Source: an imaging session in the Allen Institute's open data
# Inhibitory cells in visual cortex register every change while a novice mouse answers late, then quits

The mouse in this session was still learning to lick when a flashing grating changed orientation. For about 40 minutes it stayed in place and tried, often answering too late to be paid. Then it gave up and began to run. The same 818 inhibitory neurons in its primary visual cortex were watched throughout.

These cells signalled the new orientation at every change, whatever the mouse did. Their overall activity, however, was governed by the animal's body and state, and climbed from about 7% to 16% above baseline once the running began. About one cell in nine, nearly all of them deep, stood apart by following each flash and gaining little from running. The circuit also answered the end of each flash with a delayed rebound, which largely vanished once the running began.

## The circuit and the experiment

Cortical inhibitory neurons fall into a few families. Parvalbumin (PV) cells inhibit the cell bodies of excitatory neurons, and somatostatin (SST) cells inhibit their dendrites. VIP cells mainly inhibit other inhibitory cells, especially SST cells. Layer 1, at the surface, has its own inhibitory cells among fibres arriving from distant regions. Other work shows that the families respond differently to arousal: VIP cells and the Lamp5 family common in layer 1 tend to be more active during running, whereas some PV and SST types favour quiet states (Bugeon et al., 2022, Nature).

In this adult male mouse, the calcium indicator jGCaMP8s was targeted to inhibitory neurons of all families, so any family name given below is a guess. Eight planes, each 400 µm across, were imaged 9.5 times a second at depths from 39 to 314 µm, from layer 1 to about the bottom of layer 2/3. Activity is given as percent ΔF/F, the change in a cell's fluorescence relative to its baseline, after removing the glow of the surrounding fibres, or neuropil.

A static grating appeared for a quarter of a second, followed by half a second of grey, 4,796 times. On 264 occasions, always at least ten flashes apart, it switched between vertical and horizontal, and a lick within about 0.7 s earned water. Each orientation came in two versions, turned 180° from each other. The names vertical and horizontal follow the usual convention for the recorded angles. Flashed gratings are an early stage of a training course that later moves to natural images (Garrett et al., 2020, eLife).

## The cells register changes that the mouse misses

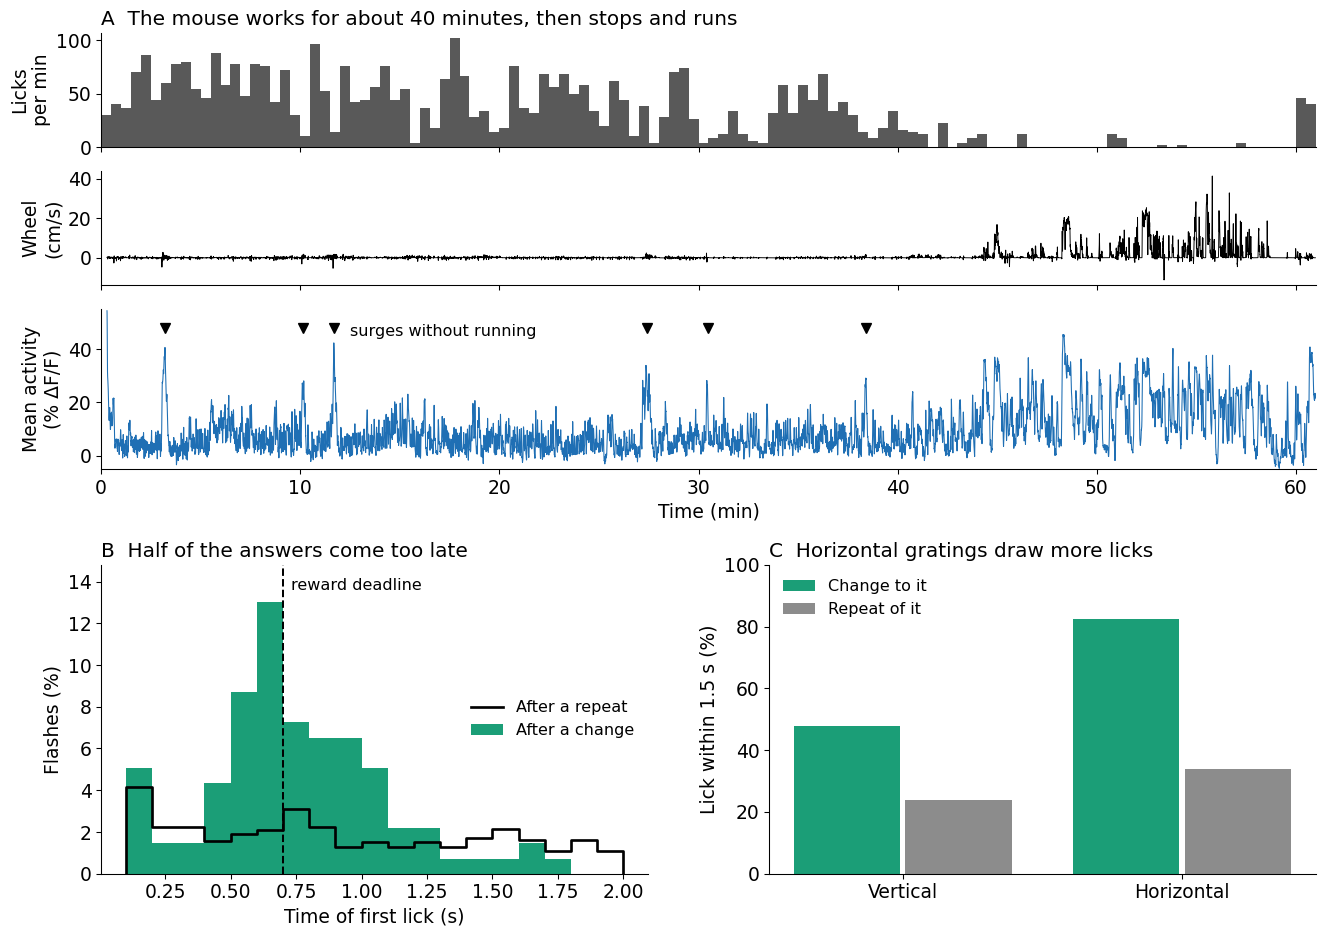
During the first 41 minutes, the working period, the mouse licked within 1.5 s of 90 of the 138 changes that came without free water. That is 65%, against 28% after repeats shown when a change could have come, so it had begun to grasp the rule. But its median delay was 0.67 s, and 43 of the 90 answers came too late. It was also lopsided, answering 83% of changes to horizontal and 48% of changes to vertical. After minute 41 it answered only 7 of 109 changes, and from minute 44 it ran in bouts.

The inhibitory population showed no such lapses. Its inferred firing in the first 0.35 s identified the new orientation at all 264 changes, using a readout learned from other parts of the hour. This included every change the mouse ignored. The fluorescence level alone was right on only 64% of first flashes, and on virtually all later ones, most likely because calcium from the previous grating lingers.

What did foreshadow a miss was fidgeting, which the cells reflected. During the working period, activity just before a change averaged 3.9% ΔF/F when the mouse went on to lick and 7.4% when it did not. But the wheel had also moved about four times as much before misses, and for equal movement the difference fell below 1% and was no longer reliable. There is thus no sign that stronger inhibition itself caused the misses. The limit on performance probably lies in turning an available visual signal into a timely action.

## A deep minority follows the flash, and the rest follow the animal

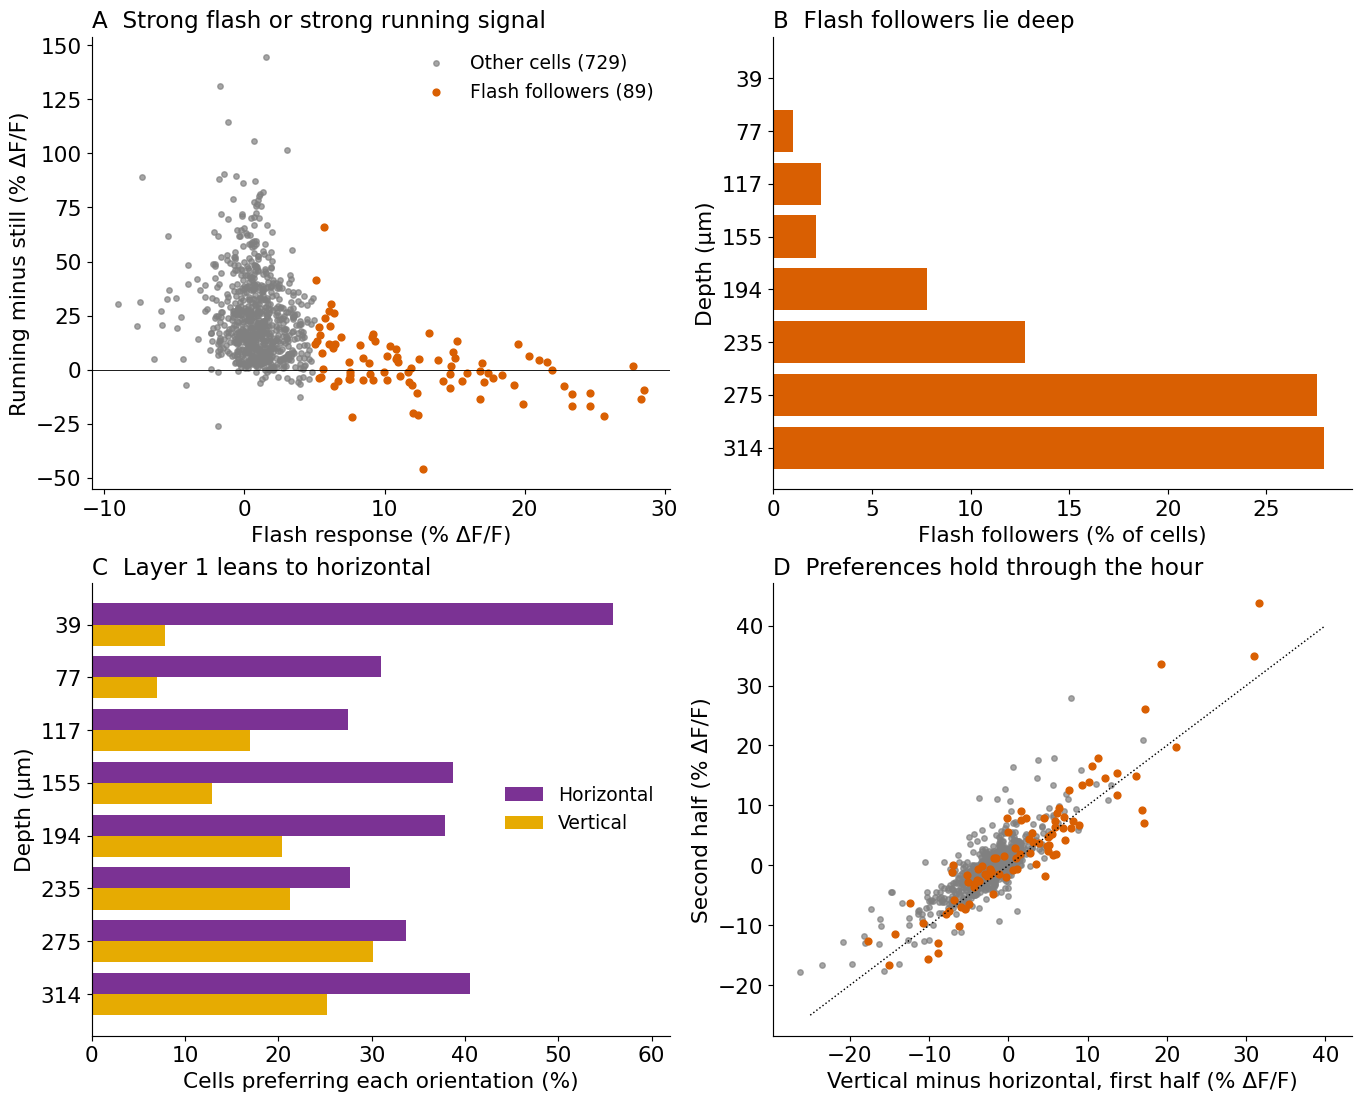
With the mouse still, 57% of cells were reliably more active during and just after the flash than at the end of the grey gap, but most responses were tiny. Only 89 cells, 11% of the total, exceeded 5% ΔF/F. These flash followers, the tail of a continuous range, had a median response of 11% and supplied more than half of the population's summed flash-driven increase. They made up none of the 77 cells at 39 µm, about 2% of cells at 117 and 155 µm, and 28% at 275 and 314 µm. The cells' flash responses were nearly identical in the two halves of the hour (correlation 0.96).

Compared with the pauses between bouts, running raised activity in 87% of all cells and lowered it in 4%. The followers were the exception. Their median change with running was zero, against a rise of 20% ΔF/F in all other cells and 23% in other cells at similar depths. Of the 36 cells that running suppressed, 26 were followers. Their flash response also changed little, at 10.5% during running and 10.9% during stillness. The exact zero depends on removing the neuropil glow. Before its removal, followers brightened by 6% while their surroundings brightened by 9%; other cells brightened by 10% against surroundings of 5%. The followers' level did rise late in the hour, in pauses as well as bouts, so that in running they stood about 7% above the stillness of the working period.

The followers therefore appear to supply a visually timed pulse of inhibition of similar strength in stillness and running. SST cells are plausible candidates, because they favour high-contrast gratings, which suppress many VIP cells (Millman et al., 2020, eLife). Against this, running usually increases both SST and PV activity during visual stimulation (Pakan et al., 2016, eLife). The followers may be a subtype in which extra excitation during running is cancelled by extra inhibition from VIP cells. That is a guess.

The division was sharpest at rest. During running, the small flash response of the other cells roughly tripled, to about 2% ΔF/F, and about twice as many cells as in stillness exceeded 5%.

The majority did not need locomotion to enter their running state. Six times during the working period, the population surged for several seconds to around 30% ΔF/F, the level it later reached in running. The wheel only rocked back and forth, with net speeds below 1 cm/s. The cells that rose most in these surges were those that later rose most in running (correlation 0.82). The mouse may have been grooming or resettling. A shared arousal input, perhaps acetylcholine or noradrenaline, would explain the match better than a signal of speed.

This shared drive goes with dense, graded activity. From one flash to the next, the median pair of cells had a correlation of 0.25, and one common fluctuation accounted for 32% of the variance. Much of this accompanied movement, since in the still, working mouse the values fell to 0.11 and 15%. On the same timescale, only 3% of cells had the strongly skewed trace (skewness above 3) expected of a neuron that is silent between rare bursts. Distinct transients, more than four times the noise, came about 0.6 times a minute in the median cell and lasted on the order of a second.

## Preferences are stable, but their balance shifts with running

In the still mouse, 443 cells (54%) held a different average level of activity under the two orientations, with a median difference of 3.9% ΔF/F. Shuffling the orientations typically left no such cells. Preferences lasted: of 407 cells selective in the first half of the hour, 92% leaned the same way in the second. A readout learned in the first 20 minutes was 99.7% correct on repeated flashes in the last 20.

The preferences were unevenly shared. Overall, 293 cells favoured horizontal and 150 vertical. In the two shallowest planes, roughly layer 1, the count was 74 to 13. The deep flash followers leaned the other way, with 45 for vertical and 25 for horizontal. One possible mechanism is that vertical gratings drive the followers harder, and the followers then inhibit cells above them, as SST cells with ascending axons could.

The horizontal majority was not permanent. During the working period, horizontal cells outnumbered vertical ones by 340 to 105. During running the count reversed, to 63 against 233, although it rests on less data. The still moments after the mouse quit fell in between and were too variable to tell apart from the working period. Cells largely kept their rank order between working and running (correlation 0.61), so the whole distribution seems to have slid towards vertical. A cell's measured preference may thus combine a stable visual part with a shared part that depends on state.

The early excess survived allowance for recent licking and wheel movement, but it came mostly from one of the two horizontal gratings. That grating lifted mean activity 2.4% ΔF/F above the vertical ones, against 0.4% for its twin, yet it drew no more licks. The excess is therefore more likely a response to a particular pattern than a readiness to act.

Single cells also distinguished gratings that the task treated as equivalent. The two horizontal versions evoked different activity in 43% of cells, and the two vertical versions in 27%. These differences were about as large as those between orientations, and the population identified which of the four gratings was showing on 93% of flashes. Turning a grating by 180° presumably moves its light and dark bars. If so, these interneurons carry information about bar position. They need not sample their inputs selectively to do so, because even the neuropil told the two horizontal versions apart on 95% of flashes, as expected if this small patch of cortex views the same few bars.

## The circuit rebounds after each flash, until the running starts

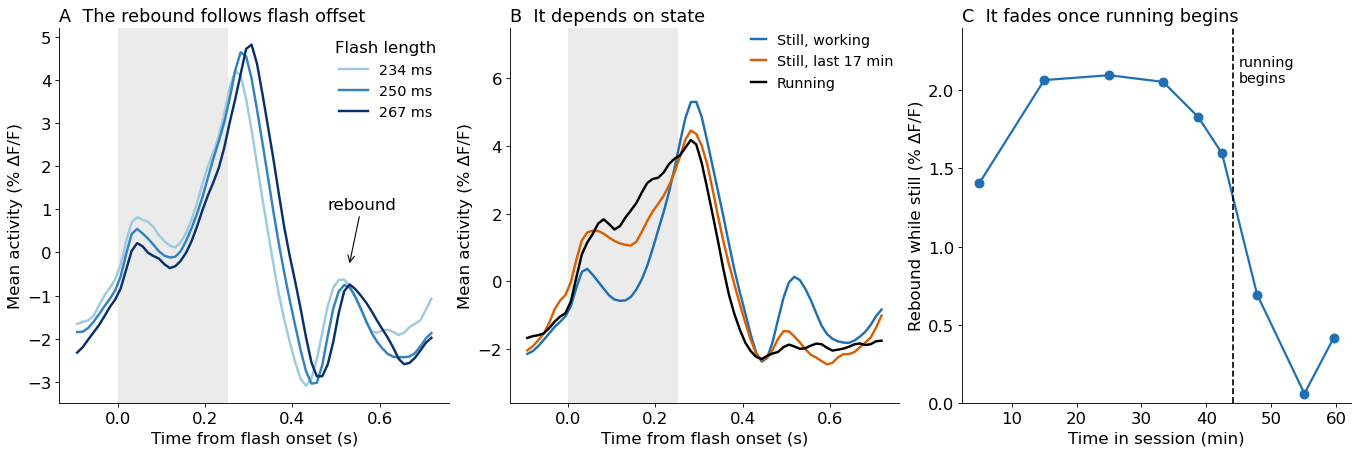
Cells at 155 µm and deeper answered each flash, on average, with three peaks of activity. A small one came at about 0.05 s, the largest at 0.29 s, and a third at 0.52 s, while the screen was blank. Their spacing corresponds to about four cycles a second. Absolute times are uncertain by some tens of milliseconds, but the intervals are not affected.

The flashes happened to vary slightly in length, which reveals what each peak is tied to. Lengthening the flash by 33 ms left the first peak in place. It delayed the main peak by 31 ms, the following trough by 32 ms and the third peak by 22 ms. The main peak is therefore timed by the grating's disappearance, and the third is mainly a rebound from it.

In the still, working mouse, the rebound stood 1.9% ΔF/F above the troughs on either side, and it was detectable in 43% of all cells. It was less than half as large in the three shallowest planes. It was equal for the two orientations and was present in both uncorrected fluorescence and neuropil.

The rebound shrank to 0.7% during licking and to 0.15% during running. More surprisingly, it stayed small, at 0.4%, in the still pauses of the last 17 minutes, although the main peak remained. It did not recover in the final two minutes, when mean activity during stillness was at its lowest. Quitting alone did not remove it: although it had begun to slip, it was still 1.6% in the three minutes between giving up and starting to run. Two periods of stillness that look alike at the wheel can thus be different cortical states.

Familiar gratings are known to evoke oscillations near 5 Hz in mouse visual cortex (Gao, Lim and Chubykin, 2021, Journal of Neuroscience). The rebound may be a heavily damped relative of that rhythm, generated between thalamus and cortex and suppressed by lasting arousal. This session cannot establish that. The flash itself lasted about one cycle, so a delayed response to its offset would look similar, and the mouse changed state only once.

## Much of the response to a change accompanies action

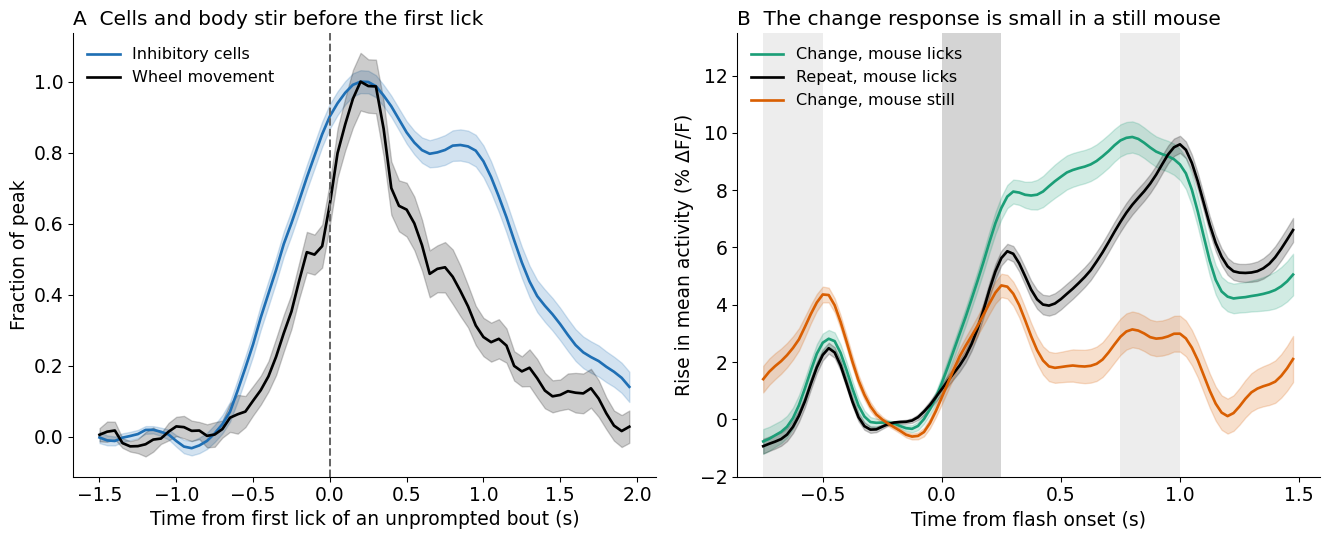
The mouse made 258 unprompted bouts of licking well away from any change. Inhibitory activity began to climb about half a second before the first lick. Between 0.4 and 0.1 s before it, 85% of cells were reliably elevated, and only 1.5% were lowered. The mean rise was 4.3% ΔF/F, and it was about twice as large in the deepest planes as in the upper ones.

The body was stirring too. In 97% of bouts the mouse rocked the wheel, typically by about 6 mm, and this movement trailed the neural rise by only about 0.14 s, too little to be sure that the cells led the body. In 47 similar twitches with no licking, the cells rose nearly as much as in twitches with licking (6.8% against 7.2%). The early rise is probably a general signal of starting to move, with little that is specific to deciding to lick.

A cell's rise before licks barely predicted its rise during sustained running (correlation 0.17). It did predict its rise in the first moments of a run (0.6), a resemblance that halved within two seconds. Movement thus seems to recruit a fast pattern and then a slow one, either through different inputs or because the cells respond at different speeds.

This movement signal shapes what looks like a response to change. In the grey gap after a change that drew a lick, activity was 8.9% ΔF/F higher than in the preceding gap. When the mouse moved without licking, the excess was 8.4%. When it stayed still, the excess was only 2.1%. In a still animal, a change mostly altered which cells were active.

Movement is probably not the whole explanation. Similarly timed licks after a mere repeat came with an excess of about 5%, little more than half of that after a change, although the mouse also moved less. The small late excess in the still mouse was reliable in 18% of cells. And in its first 0.2 s, a new grating lifted activity 1 to 2% more than a repeat did, with no reliable difference between stillness and running. This remainder may come from inputs that have not adapted to the repeated grating.

One apparent signal may be an artefact. A set of 125 mostly deep cells brightened just after the last lick of a bout, as though signalling the end of the action, while 133 others dimmed. But the two sets also flickered in opposite directions with each individual lick. Tissue moving through the focal plane would do this, so they cannot be counted as cells that signal stopping. Such motion is unlikely to explain the rise before licking, which had the same sign in nearly all cells at every depth, though it may distort its size in individual cells and at depth.

## What remains open

These findings come from one hour in one mouse, without measurements of the pupil, the face or excitatory neurons. Quitting, running and probable satiety all arrived late, so their effects cannot be fully separated, and nothing here shows what learning itself changed. The clearest prediction concerns cell identity. If the deep flash followers are a distinct type, molecular labelling should separate them from immediate neighbours that barely follow the flash at rest but respond strongly whenever the animal runs.

